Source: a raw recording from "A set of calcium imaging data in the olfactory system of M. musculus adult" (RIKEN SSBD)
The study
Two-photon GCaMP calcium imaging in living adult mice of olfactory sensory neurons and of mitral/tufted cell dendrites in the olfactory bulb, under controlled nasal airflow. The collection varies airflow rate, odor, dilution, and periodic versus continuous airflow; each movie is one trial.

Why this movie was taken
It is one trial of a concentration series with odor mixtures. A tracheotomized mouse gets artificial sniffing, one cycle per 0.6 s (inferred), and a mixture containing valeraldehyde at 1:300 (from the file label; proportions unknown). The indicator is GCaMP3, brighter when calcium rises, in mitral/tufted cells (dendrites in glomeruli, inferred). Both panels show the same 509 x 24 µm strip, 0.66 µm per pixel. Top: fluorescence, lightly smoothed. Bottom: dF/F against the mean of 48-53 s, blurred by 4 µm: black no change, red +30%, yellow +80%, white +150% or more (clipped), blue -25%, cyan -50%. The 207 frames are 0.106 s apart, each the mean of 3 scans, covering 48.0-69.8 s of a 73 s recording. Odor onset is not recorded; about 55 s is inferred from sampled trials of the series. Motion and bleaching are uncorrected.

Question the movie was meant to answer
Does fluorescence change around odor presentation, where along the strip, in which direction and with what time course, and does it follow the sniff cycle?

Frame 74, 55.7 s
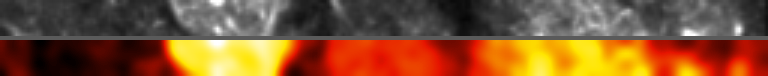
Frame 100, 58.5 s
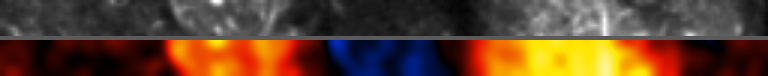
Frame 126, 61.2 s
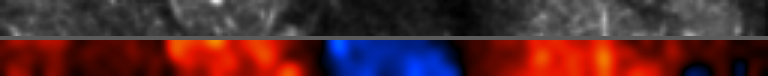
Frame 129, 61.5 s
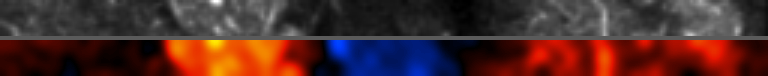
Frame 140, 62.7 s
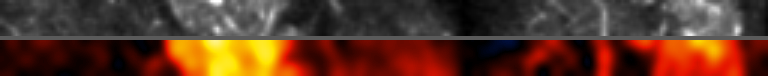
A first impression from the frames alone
Three territories weaken as the third glomerulus builds, and all strengthen after it fails. Seen: as the third builds to about +110%, the first falls from about +90 to +50%, the second goes from +35% to below baseline, and the end patch's spots fade almost to baseline. Within about 0.5-2 s of the third's last pulse, the end patch rises to +40-45%, the first to +70%, and the second returns above baseline. The notes treat these mostly separately. Inference: they may share one cause. One option is lateral inhibition driven by the third. Another is peripheral: a mixture component that antagonizes the receptors of the other territories and washes out before their agonist would give joint weakening and joint release at offset. Odorant antagonism at receptors is known from other work. Ordinary adaptation could explain the early declines but not the joint later rise. Against a simple third-driven account, the first is roughly flat from 58.6 to 61.0 s, and in a benzaldehyde trial with an equally strong third the second's average stays near baseline.

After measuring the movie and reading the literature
Glomeruli fade during strong odor, revive afterwards
In one of three trials in a mouse, three patches of the smell-relay area weakened during a strong odor mixture and brightened again after a fourth patch switched off, but the other two trials, labelled with a different odor, did not repeat this joint pattern and speak against the fourth patch alone being the cause.

What cannot be tested comes first. There is no repeat of this mixture, no single-component trial, no odor trace and no sensory-terminal movie among the files, so the cause stays open. The joint pattern is seen in 1 of 3 movies.

Within that movie it is clear. In the trial labelled valeraldehyde mixture 1:300, three territories respond and then weaken as the third glomerulus reaches its plateau. When the third collapses (steepest at 60.9 s), the end patch, the first and the second grow, with half-rises at 61.75, 61.86 and 62.71 s. This holds in 15 of 16, 18 of 18 and 8 of 8 columns, is far above baseline scatter, and is not lateral motion, clipping or repeated frames.

The territories do not behave as one unit. The second sinks below baseline and loses most of its sniff rhythm; the first keeps its rhythm while its mean falls. The end patch mixes spots that fade and slowly return with neuropil most active after odor. What is shared is the timing of odor withdrawal.

The third alone is a poor cause. The others keep falling while it is already declining. At benzaldehyde-labelled 1:900 it is at least as strong, yet the first falls at offset. At 1:2700 the second is lowest after the third is off. Odor label and dilution change together, so dose cannot be separated from odor.

My best account, inferred and at about even odds, is glomerulus-specific suppression or adaptation that is relieved as odor falls. After offset the sniff phase stays ahead of baseline in 9 of 9 territory-trials while the far-left strip stays near its baseline, suggesting lingering odor. Against it, the same lead occurs where the first does not rebound; the end patch's lead grows after odor in this trial; the far-left strip itself shifts during odor; and the 1:2700 dip then hump is not simple washout. Pooled inhibition from outside the strip is the strongest rival; an antagonist washing out first is possible.

The nearest paper opened, PMC13066794, already describes inverted post-odor activity with rebound in mouse mitral/tufted glomeruli. Non-monotonic concentration responses (PMC11908152), adapting input (PMC8059884) and sensory antagonism (PMC7335155) are also in print. What is left as new is one unreplicated trial in which rhythm and level fail separately in neighbouring glomeruli before a shared rise. The source paper could not be read and may show it.

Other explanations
1. LATERAL INHIBITION FROM THE THIRD ALONE, about 0.07. For: correlation with the third across offset -0.85, -0.89, -0.79 in Valmix300, and second -0.88 in Bzmix900. Against: during odor the correlations are positive (0.56-0.66); the others keep falling while the third falls; Bzmix900's third is at least as strong with weaker declines and the first moving the wrong way (+0.98); in Bzmix2700 the second is lowest once the third is off.

2. POOLED INHIBITION from many glomeruli, mostly outside the strip, with post-inhibitory or afterimage activity, about 0.28. For: a known kind (PMC13066794, PMC11908152); it allows a common hump in Bzmix2700. Against: the second loses rhythm, the first does not. The test (wide-field imaging) cannot be run here.

3. A MIXTURE COMPONENT ANTAGONIZING RECEPTORS and washing out first, about 0.1. For: antagonism is common in sensory neurons (PMC7335155); an odor-like phase after offset fits a lingering agonist. Against: the recoveries are staggered; the joint release is in 1 of 3 mixture trials and the first goes the opposite way in 2 of 3. Component-alone trials cannot be tested here.

4. ADAPTATION WITHOUT RELEASE, about 0.03: fails because responses rise after odor withdrawal.

5. MOTION, FOCUS, BLEACHING, DISPLAY, about 0.02 (see observation).

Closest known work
NEAREST: PMC13066794 (opened): mouse mitral/tufted dendrites in glomeruli, 5-s odors; odor-on and odor-off patterns anticorrelated, with rebound excitation of suppressed glomeruli mentioned. Same: cell type, rebound (second glomerulus), post-odor suppression of an active one (third). Differs: Thy1-GCaMP6f, no artificial sniffing described in the passages read, single odors; our first glomerulus is excited both during and after odor. Left as new: one unreplicated trial showing the sniff-locked and sustained parts of the signal failing separately in neighbouring glomeruli before a shared rise.

PMC11908152 (opened): mitral/tufted glomeruli often non-monotonic with concentration, modelled by intra- and interglomerular inhibition. Same: more odor can give less output. Differs: it reports a smaller response rather than rapid adaptation; offset not treated in the passages read.

PMC8059884 (opened): glutamate input adapts more at higher concentration, and suppressed calcium nearly always goes with suppressed glutamate. Same: concentration-dependent adaptation. Differs: offset increase not covered in the passages read.

PMC7335155 (opened): antagonism widespread in sensory neurons. Differs: no offset release in the passages read.

PMC6397952 (opened): some mitral/tufted cells respond to concentration decrements. Differs: spikes of units.

PMC4585128 (not opened; abstract opening): habituation reflects reduced peripheral input.

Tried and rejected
Lateral motion, duplicate frames and saturation as causes. Cross-correlation with the third as evidence of causation: negative at offset in Valmix300, positive during odor, and reversed for the first in Bzmix900. The end patch as one unit. Display-floor clipping as the cause of the second's flat trace. Monotonic washout alone in Bzmix2700. Phase lead as specific to the rebound: rejected, since it is also present without rebound. Trials 40 and 42 were not available.

